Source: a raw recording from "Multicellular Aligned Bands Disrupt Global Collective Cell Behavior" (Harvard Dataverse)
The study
The authors confine primary pig aortic valve interstitial cells to microcontact-printed circular collagen islands, nominally 400 µm across, on polyacrylamide gels of about 20 kPa, and study the cells' collective behaviour. Separate experiments image untreated islands daily, record time-lapses, or deplete calcium with EDTA.

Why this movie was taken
It is one of several time-lapses of single untreated islands, made to follow cells continuously for about a day. No stimulus is recorded, and it was not chosen for what it shows, so it may be uneventful. Cell type is inferred from the paper; culture age at the start is unknown. Grey is phase contrast. Red is the authors' overlay, inferred to be propidium iodide (dead-cell nuclei), reportedly applied at the start; its brightness is uncalibrated and changes throughout the experiment, so fading does not show recovery or clearance. There are 50 frames; no time or scale is printed. About 30 min per frame (roughly 24.5 h in all) and 1 µm per pixel are inferred. The crop follows the island; black margins lie outside the camera field and may hide part of it. Abrupt whole-frame focus or shading changes are artefacts. Grey was normalised to each frame's median.

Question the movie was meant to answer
How do the cells in a confined island move and arrange themselves over about a day, and where are red-marked nuclei found?

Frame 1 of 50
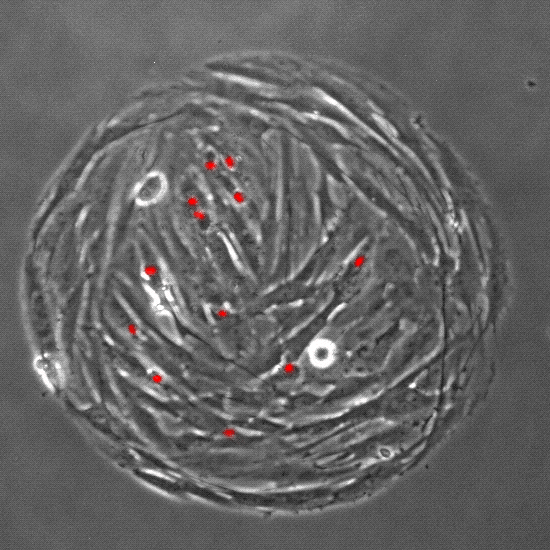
Valve interstitial cells are the fibroblast-like cells that maintain the aortic leaflet's collagen matrix. They grip collagen through integrins and pull on it with actomyosin, and on stiff substrates many become contractile myofibroblasts. Here the collagen island gives them adhesion only inside a circle, so the sheet cannot spread outward. In other confined spindle-cell cultures, cells align with their neighbours and with the boundary, and a circle makes perfect alignment impossible, forcing defects in the interior. This movie asks how such an untreated sheet rearranges over about a day, and where its dead cells lie.

The island is already confluent and strongly ordered. Elongated cells wrap around the edge in a multi-cell circumferential band, while interior cells form straighter domains that run in different directions and meet at an angle near the centre, probably at an orientation defect. About a dozen nuclei carry the presumed propidium iodide mark, which enters cells whose membranes have failed. All lie inside the peripheral band, with a cluster of five in the upper interior, so death is scattered but not at the rim; one frame cannot say why. Two rounded, phase-bright cells are unmarked and could be dividing, loosely attached or dying. Movement cannot yet be judged.

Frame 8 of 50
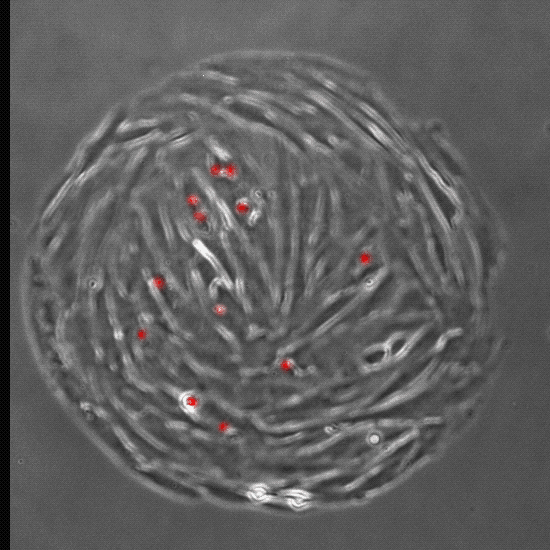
The confluent island is still making new cells without losing its order. At the lower rim, a cell swells into an oval and by the next frame is two bright bodies lying end to end along the edge. A rounded cell in the right interior likewise becomes a joined pair, and a third near the centre gives way to bright, elongating cells. These look like mitoses: cells loosen their adhesions, round up, divide, then respread between aligned neighbours, although no chromosomes are seen. The two rounded cells noted at the start vanished by the following frame, so they too may have divided, or detached.

The circumferential band and the fan of interior cells meeting near the centre both persist, but they do not move alike. Band cells already creep counterclockwise along the edge, by about 2 µm per half hour, while the interior hardly turns. No new marked nuclei appear: the same twelve remain inside the rim band. Most shift little, but one at the lower left travels inward toward the bottom and now sits in a rounded, phase-bright body, probably a corpse being pushed or carried by moving neighbours.

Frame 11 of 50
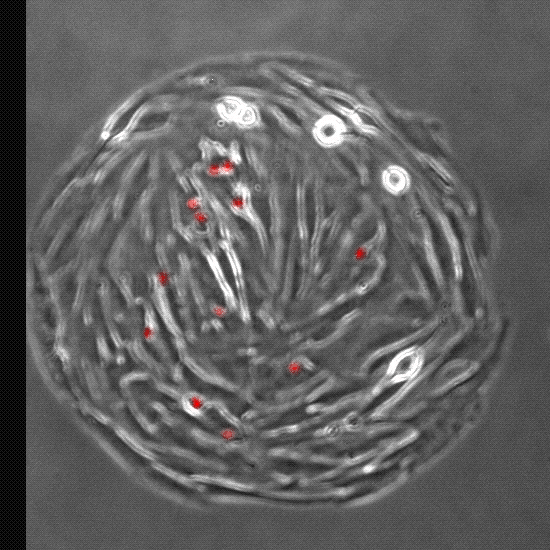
Division now comes in a wave, mainly in the circumferential band. The lower-rim pair flattens into aligned cells within a frame, and a second bright pair appears in the upper-right band and is gone just as fast. In the upper band, a cell that swelled to an oval in the preceding frame is now a touching pair. Another, lens-shaped between its neighbours one frame ago, is now fully round, a second round cell lies nearby, and a swollen oval sits in the lower-right interior. These three are probably entering mitosis, though their outcome is not yet seen. Rounding and splitting within roughly an hour suits mitosis, in which cortical tension rises as adhesions loosen.

Daughters seem to respread along the local axis, so division adds cells without erasing the band or the fan. In other confined sheets, tension at the edge favours proliferation; that may apply here.

The same twelve marked nuclei stay inside the rim, shifting by about 15 µm or less, so the interior does not turn as a body. The band keeps a weak counterclockwise creep, slower than before. If dye was only added at the start, later deaths could go unmarked.

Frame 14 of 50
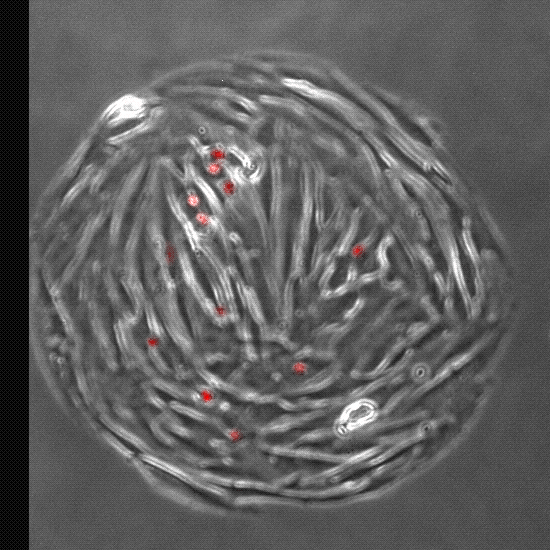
The island keeps dividing, with rounding no longer concentrated in the band. The lower-right oval becomes a bright pair and disappears into the aligned cells; the two round cells in the upper-right band lose their roundness and flatten, consistent with division, though neither gives a clear pair. A rim cell at the upper left swells, splits in two and begins flattening within three frames. In the interior, one cell rounds up and respreads among the elongated cells, and another rounds up beside the marked cluster and is already reopening. An oval at the lower right has yet to resolve. The band and fan absorb all this, probably because neighbours guide respreading cells.

The twelve marked nuclei remain inside the rim but now shift further. The upper pair turns from side-by-side to stacked as the adjacent cell rounds, perhaps pushed by it. At left, one travels about 25 µm upward along the cell axis and looks drawn out, while a neighbour drifts about 10 µm downward; these opposed paths suggest local streaming or shear inside the fan. The band around them moves together instead, all sectors creeping counterclockwise by about 2 µm per half hour.

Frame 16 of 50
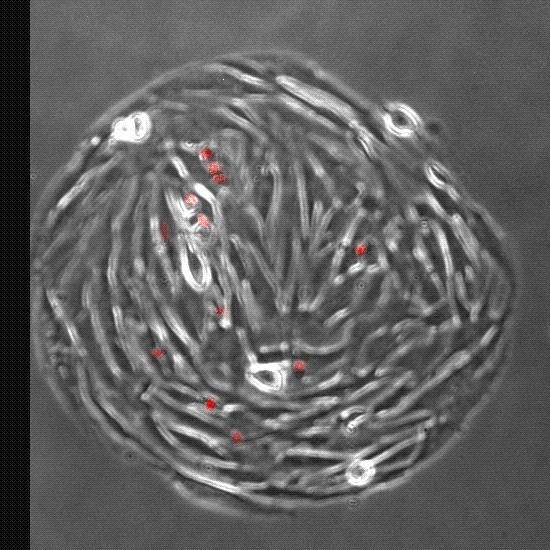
Rounding resumes in both band and interior, so division probably continues under confinement. By now single round or swollen cells have appeared in the lower-right band, at the upper-right rim, in the left interior and just below the fan's tip. The last keeps straight arms to its surroundings, probably retraction fibres or remaining adhesions of a cell about to enter mitosis. None has yet split. The lower-right oval has shrunk to small bright remnants among aligned cells; respreading after division is likely, but no clear pair appeared.

At the upper left, a round cell becomes a touching pair. It lies about 20 µm further in than the rim pair that had already split and begun to flatten there, so a neighbour is probably dividing in turn.

All twelve marked nuclei remain inside the rim. The drawn-out one continues about 20 µm up the left interior while the two nuclei lower on that side drift about 10 µm downward, strengthening the case for local opposing streams. The three uppermost fall into a line as cells beside them reshape. Band and fan hold.

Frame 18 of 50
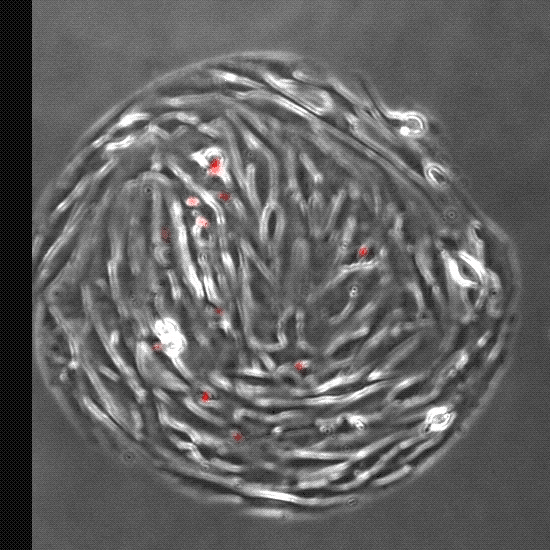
The island's division wave carries on, and several of the cells that had rounded now resolve. At the upper-right rim, the round cell becomes a bright pair, then partly flattens. The lower-right band cell breaks into an irregular bright doublet and merges into aligned cells. The left-interior oval gives way to long cells lying along the local axis, and the cell below the fan's tip respreads, without a clear pair. A cell in the lower-left band rounds and flattens within about an hour. New candidates follow: a bright doublet beside a marked nucleus in the left interior, a lens-shaped cell at right whose bright edges suggest it is starting to round, and a round cell in the lower-right band. The small oval at the right rim persists, so it may be something else.

No new nuclei are marked. The top two now overlap beside or under a bright, reshaping cell, while the third slips about 20 µm downward, probably displaced by local remodelling. Elsewhere the opposed left-side drift stalls, so those interior streams are brief, whereas the band's counterclockwise creep goes on.

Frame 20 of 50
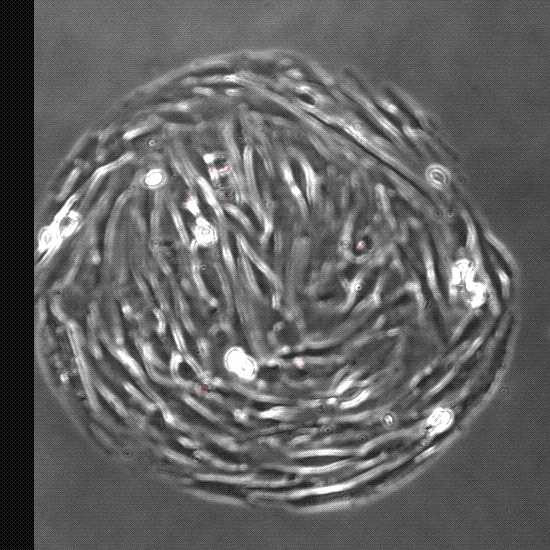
The island's cells keep dividing, and this interval shows the sequence most clearly. At the left rim an oval cell becomes two rounded bodies lying along the edge. Below the centre-left, an elongated region produces a round cell, then a bright joined pair, and at right the lens-shaped cell completes a full ring that resolves into an irregular doublet. Each splits within one frame, roughly 30 minutes, as expected for cytokinesis. The left-interior doublet has already become long cells along the local axis, supporting respreading guided by neighbours. A compact cell in the upper-left interior and the lower-right round cell remain unresolved; the latter has stayed round for three frames.

No new marked nuclei appear, and drift is slight. All twelve marks dim together to about a fifth of their brightness, so this is a change in dye or imaging rather than in any one corpse. The top overlapping pair's signal narrows to a crescent against a rounded body; compression or engulfment by a neighbour is possible, but the general fading could also change its outline. Band and fan persist.

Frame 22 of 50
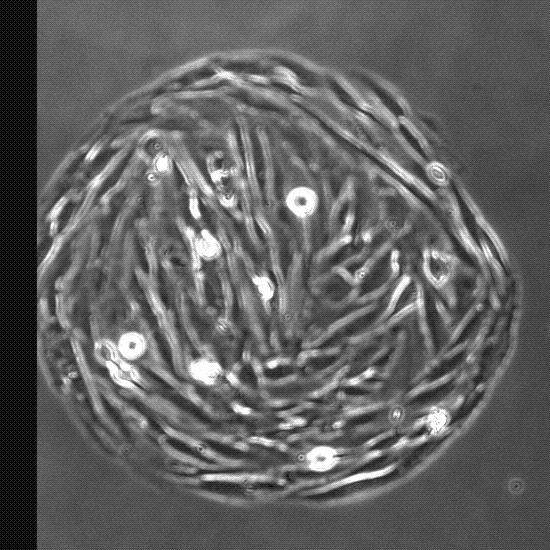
The island keeps dividing in its interior and lower band. A swollen cell in the upper interior becomes a full ring with a thin tether toward the centre, probably a retraction fibre holding its old attachment as it rounds for mitosis. Fresh rings also appear in the left interior and lower band. Near the centre and lower left, rings that arose one frame earlier collapse into irregular bright masses; these may be dividing or respreading, but no clean pairs show. The previous left-rim, right and centre-left pairs have flattened among their neighbours, so respreading can take under an hour, while band and fan hold.

The lower-right cell, rounded for five frames and now lumpy, fits normal mitosis less well than I first suggested; a stalled, detached or dying cell is plausible.

The propidium iodide signal, already fading in every nucleus, is now gone, so dead nuclei can no longer be located by dye. Two sister islands lose theirs by the same frame, which makes signal loss far likelier than clearance.

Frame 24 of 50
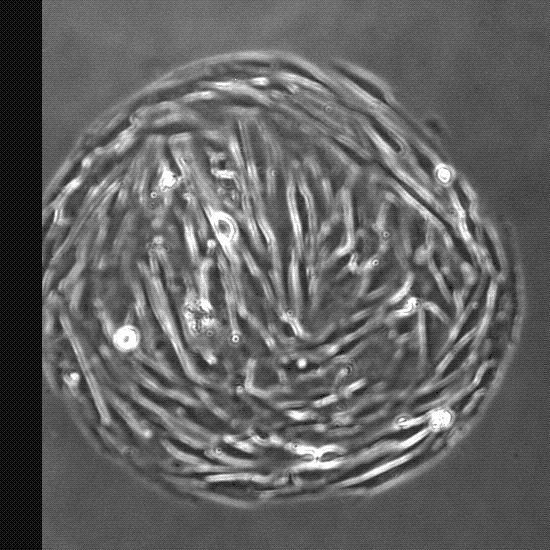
The island is still dividing, and the lower band shows the fullest sequence: its ring becomes two touching bright lobes, then flattens along the band within about an hour, as expected for cytokinesis and respreading. The tethered ring in the upper interior gives way to two long, parallel cells in the same place, probably daughters that respread along the fan's axis, though no rounded pair was caught. Rings at the right rim and in the right interior appear and reopen between frames, so brief mitoses are probably undercounted. The left-interior cell stays round throughout, and an elongated cell at the upper left is swelling.

The lower-right cell remains round and lumpy after seven frames, strengthening the case for arrest, detachment or death. A new granular, broken-up patch among the left-interior cells could be a cell blebbing or fragmenting, but with no propidium iodide signal, death cannot be confirmed. Band and fan persist.

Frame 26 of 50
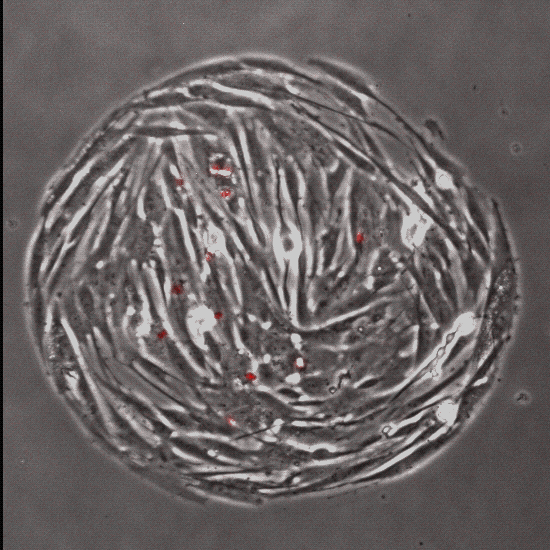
The island keeps dividing within its existing pattern, and its dead nuclei are visible again. In the fan's left half, an oval ring becomes two slender bright bodies side by side, probably daughters respreading along the local axis. The left-interior cell, round for several frames, opens irregularly without a clear pair. New cells round up at right, then reopen into angular or elongated forms. In the centre, another rounds while keeping long processes up and down the fan, consistent with mitosis under retained attachments.

The granular patch became a ring, then a compact bright mass with a marked nucleus beside it, so fragmentation is less likely than I suggested. The lower-right rounded cell persists unmarked, but later death could escape the initial dye.

Twelve propidium iodide marks return, as many as faded, all inside the rim band and mostly in the left half. Nine lie within about 20 µm of where a mark was last seen and the other three within about 50 µm, so these are very probably the same corpses, still uncleared. The finer rim texture coincides with refocusing and is not evidence of remodelling.

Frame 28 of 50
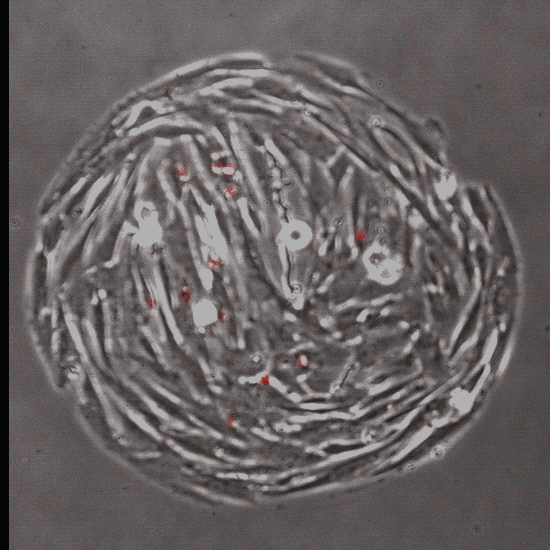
The island is still dividing, and mitotic rounding now alters its interior pattern locally. The central cell that kept long processes completes its rounding: it becomes a full ring still tied to thin threads along the fan, probably retraction fibres marking its former attachments, and remains round. At right, a ring becomes two touching lobes within a frame, probably cytokinesis, though I cannot tell whether it came from the angular cell seen there before. In the left interior, a compact bright cell lengthens into parallel strands along the local axis, consistent with daughters respreading. Another cell brightens at far left.

The sharp bend below the fan breaks into short segments; cells there may have lost a shared alignment, although softer focus exaggerates this. The peripheral band holds.

Eleven marked patches remain inside it, the topmost probably still the overlapping pair. One at left travels about 35 µm upward while most barely shift, suggesting intermittent local streaming in the interior. The long-rounded lower-right cell and the compact mass beside a marked nucleus persist undivided, favouring arrest, detachment or death.

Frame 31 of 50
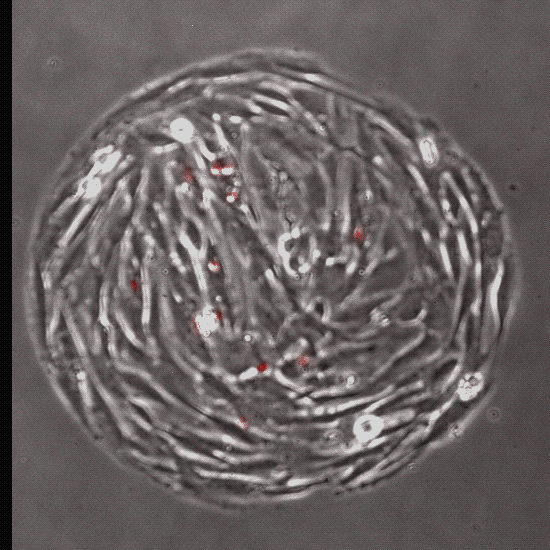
The island is still dividing, and its central cell now finishes. The tethered ring splits into two lobes stacked along its retraction fibres, then opens into a beaded, scalloped outline, probably daughters respreading. The right-hand pair also flattens. In the left interior, a large bright mass becomes long strands along the local axis within one frame, and a bright pair appears end to end in the upper-left band. A fresh ring in the lower-right interior stays unresolved.

Below the fan, cells again form long arcs sweeping toward the right, so the loss of alignment I described was transient or exaggerated by focus. The band keeps circulating: every sector moves counterclockwise, by about 3 µm per half hour.

The long-rounded lower-right cell now looks like a cluster of granules, favouring blebbing or fragmentation over mitosis, although it remains unmarked. The compact mass also turns granular. One marked nucleus moves about 35 µm down to reach it, while another farther left climbs about 25 µm. These opposed paths again suggest local shear or pushing; all marks remain inside the rim.

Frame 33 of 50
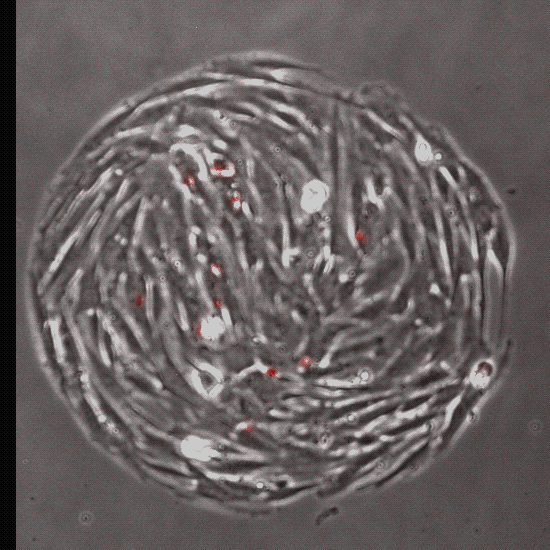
The island keeps dividing and folding the new cells into its pattern. In the lower-right interior, the ring breaks into an irregular bright mass within a frame, then merges into aligned cells, consistent with division though no clean pair shows. The upper-left band pair flattens within a frame, while the round cell nearby becomes star-shaped and then opens into strands arching over the marked cluster, so it respreads, perhaps after dividing. New rounding follows: a full sphere in the upper interior trails a beaded thread, probably a retraction fibre; an angular ring forms in the lower-left interior, and a lumpy bright mass in the lower band. The band itself slides counterclockwise somewhat faster, about 4 µm per half hour.

The same eleven marked patches remain inside the rim. The left one, which had climbed, falls back about 15 µm, and one beside the bright mass slips upward, suggesting back-and-forth jostling in the interior rather than sustained streams. That mass is compact again, so its graininess was weak evidence of fragmentation. The lower-right rounded cell now holds a dark body with a faint possible mark; if real, it would be the first at the rim.

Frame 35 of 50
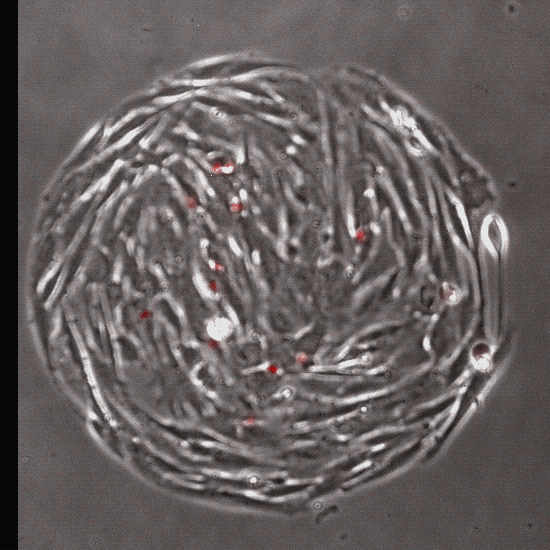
The island is probably losing cells while it keeps dividing. In the right interior, a cell with an open, angular outline at frame 34 is replaced by a granular, phase-bright body with a faint new mark, next to a separate dark body. The long-rounded lower-right cell keeps its mark, now as a reddish dark lobe beside bright granules, which favours membrane failure over arrested mitosis. If both signals are real, death now reaches the rim and some dye remained available, weakening my worry that later deaths go unmarked; autofluorescence or overlay on dark debris remain possible.

Elsewhere, the upper-interior sphere and lower-band mass flatten within a frame. The lower-left ring becomes a bright lobed mass, then opens irregularly, consistent with division. At the right rim, a cell draws into a teardrop with a long tail, perhaps starting to round.

The eleven earlier marks remain inside the rim, several shifting about 15–20 µm in different directions, again indicating local jostling, while the band around them goes on circulating counterclockwise. Band and fan persist.

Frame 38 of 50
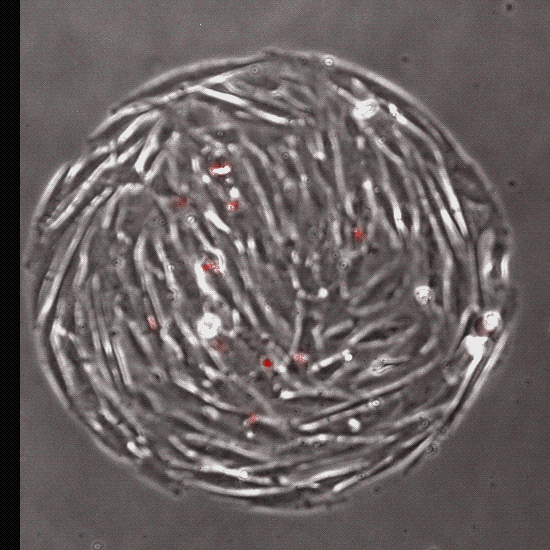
The island is still dividing, and its right rim gives one of the clearest mitoses so far. The teardrop cell becomes a full ring, then two equal lobes stacked along the edge, then flattens within about 90 minutes, so I was right to suspect rounding. Dividing along the rim probably lets both daughters respread within the adhesive boundary. Beside the marked lower-right body, a second cell rounds into a sphere on a tail and reopens into a tapered form; no pair appears.

The lower-right body remains faintly reddish and granular, still favouring death. The right-interior granular body shifts about 25 µm inward and becomes compact and bright as its mark fades; uncalibrated dye cannot tell us whether it recovered, so its death remains uncertain.

A bright, irregular cell slides roughly 40 µm counterclockwise along the upper-right band, the way the whole band is moving though faster than its average, so the edge stream may be carrying a loosely held cell. The eleven older marks stay inside the rim, but two in the left interior converge into one elongated patch, probably overlapping rather than cleared. Band and fan persist.

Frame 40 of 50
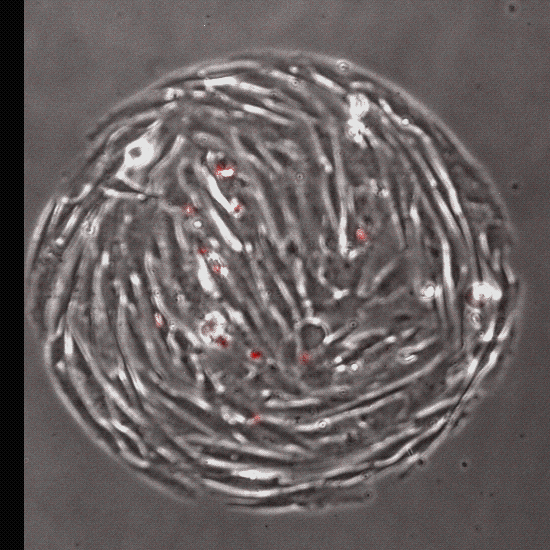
The island is still readying cells for division. In the upper-left band, where cells were long and angular a frame ago, one now swells into a bright, ring-like body with tapered arms still gripping the band, probably a cell rounding for mitosis on retained attachments. In the upper right, the bright irregular cell becomes two clustered, ragged bodies; division is possible, but the uneven outlines also fit blebbing.

Death remains mostly interior. The left-interior mass turns from a compact sphere into a ring of granules with a faint mark at its core, reviving fragmentation, though the adjacent corpse may overlap it. The two left nuclei that converged separate again, so all eleven older marks persist and merging was only overlap. At the rim, the faintly marked body moves about 30 µm upward along the edge as its tapered neighbour thins. That is the counterclockwise sense of the band, so it is probably carried by the circulating edge cells.

At the fan's tip, a dark round area edged by a bright arc appears where domains meet; it could be a small gap or a swollen cell. Band and fan persist.

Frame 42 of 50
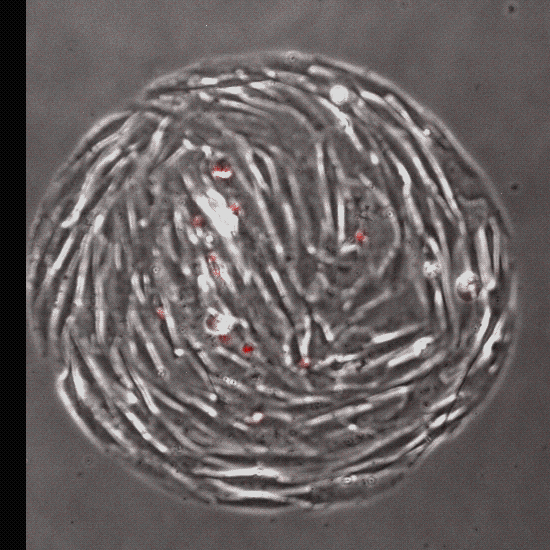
The island keeps dividing and locally reshaping while the band and fan hold. Among the marked nuclei in the upper interior, two slender bright cells give way to a lens-shaped outline, then to a thick bright mass along the fan's axis. This could be a cell contracting before division or daughters packed together, but no clear split shows. The upper-left band ring opens into angular strands and then aligned cells, so it respread without a visible pair. In the upper right, the ragged bodies become a smooth sphere and a tapering cell, making blebbing less convincing.

The round dark area at the fan's tip shrinks and is gone within an hour, replaced by branching cell processes, so either neighbours closed a gap or a swollen cell flattened. Around the right-hand marked nucleus, cells now trace an arc, a local bend in alignment.

All eleven older marks remain inside the rim. The left-interior mass passes from granules through a ring to a compact body again, so its graininess was weak evidence of fragmentation; the faintly marked rim body persists.

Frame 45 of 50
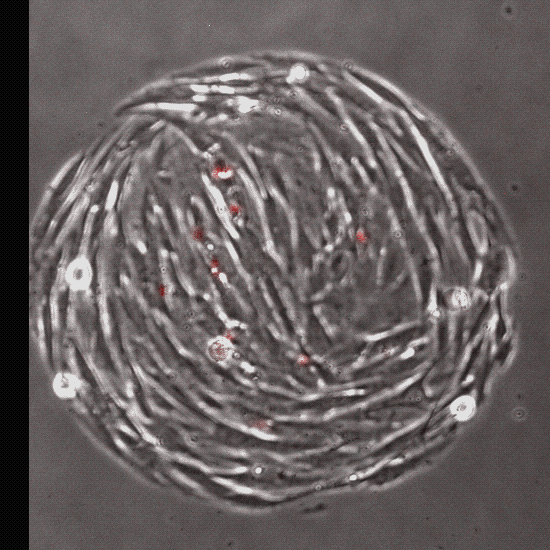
Cells in the island's outer band are rounding again, probably to divide. At the lower-left rim, a long cell retracts into a ring and stays round into the next frame; fresh rings then appear in the left band and at the lower-right rim. The left one keeps a tail along the band, as expected if it rounds on retained adhesions. None has split yet.

The upper-interior mass opens within a frame into parallel strands, favouring contracted or packed cells that respread. The upper-right sphere instead slides about 45 µm counterclockwise along the rim without dividing, so it may be only loosely attached and swept along by the edge stream. Notches deepen at the upper left and right rim, perhaps where contractile cells pull inward.

One marked nucleus near the left-interior mass apparently jumps about 55 µm left, then is no longer distinguishable; overlap, detachment or defocus could explain this. The mass itself moves about 30 µm downward and becomes a rounded body with a granular, marked core, again favouring a dying cell or an overlapping corpse. The rim body's mark fades, which cannot show recovery. Band and fan hold, but the right-interior arc breaks into short segments.

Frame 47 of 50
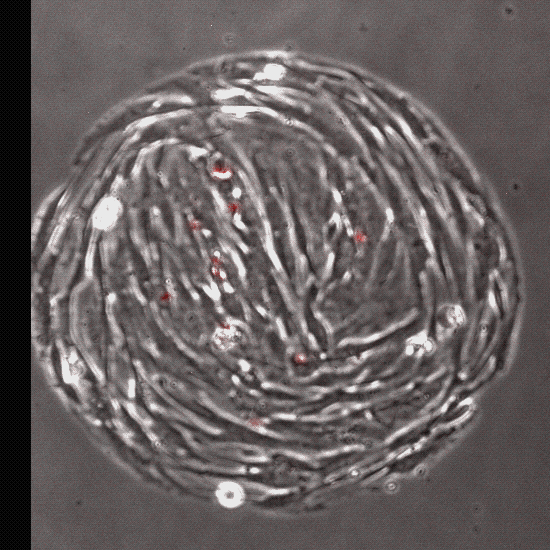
The outer band carries several of its rounded cells through division while repairing its edge. The lower-right ring becomes a lobed mass, then flattens into long cells along the rim, probably completing cytokinesis. The left-band ring opens into aligned cells without a visible pair, and the lower-left one stays an irregular bright mass. A ring in the right interior breaks into clustered bodies within a frame. Two cells newly round up, one from a long cell in the upper-left band and one at the bottom rim. The upper rim sphere moves another 25 µm or so counterclockwise, with the band beneath it.

Cells extend along the edge and fill the upper-left and right notches, so the inward pulling I suggested is reversible; a new notch lies beside the lower-right division. Above the fan's left half, angular cells smooth into an arch.

About ten marks remain, all inside the rim and mostly barely shifted. The left-interior mass is granular again beside a mark, still favouring a dying cell or overlapping corpse.

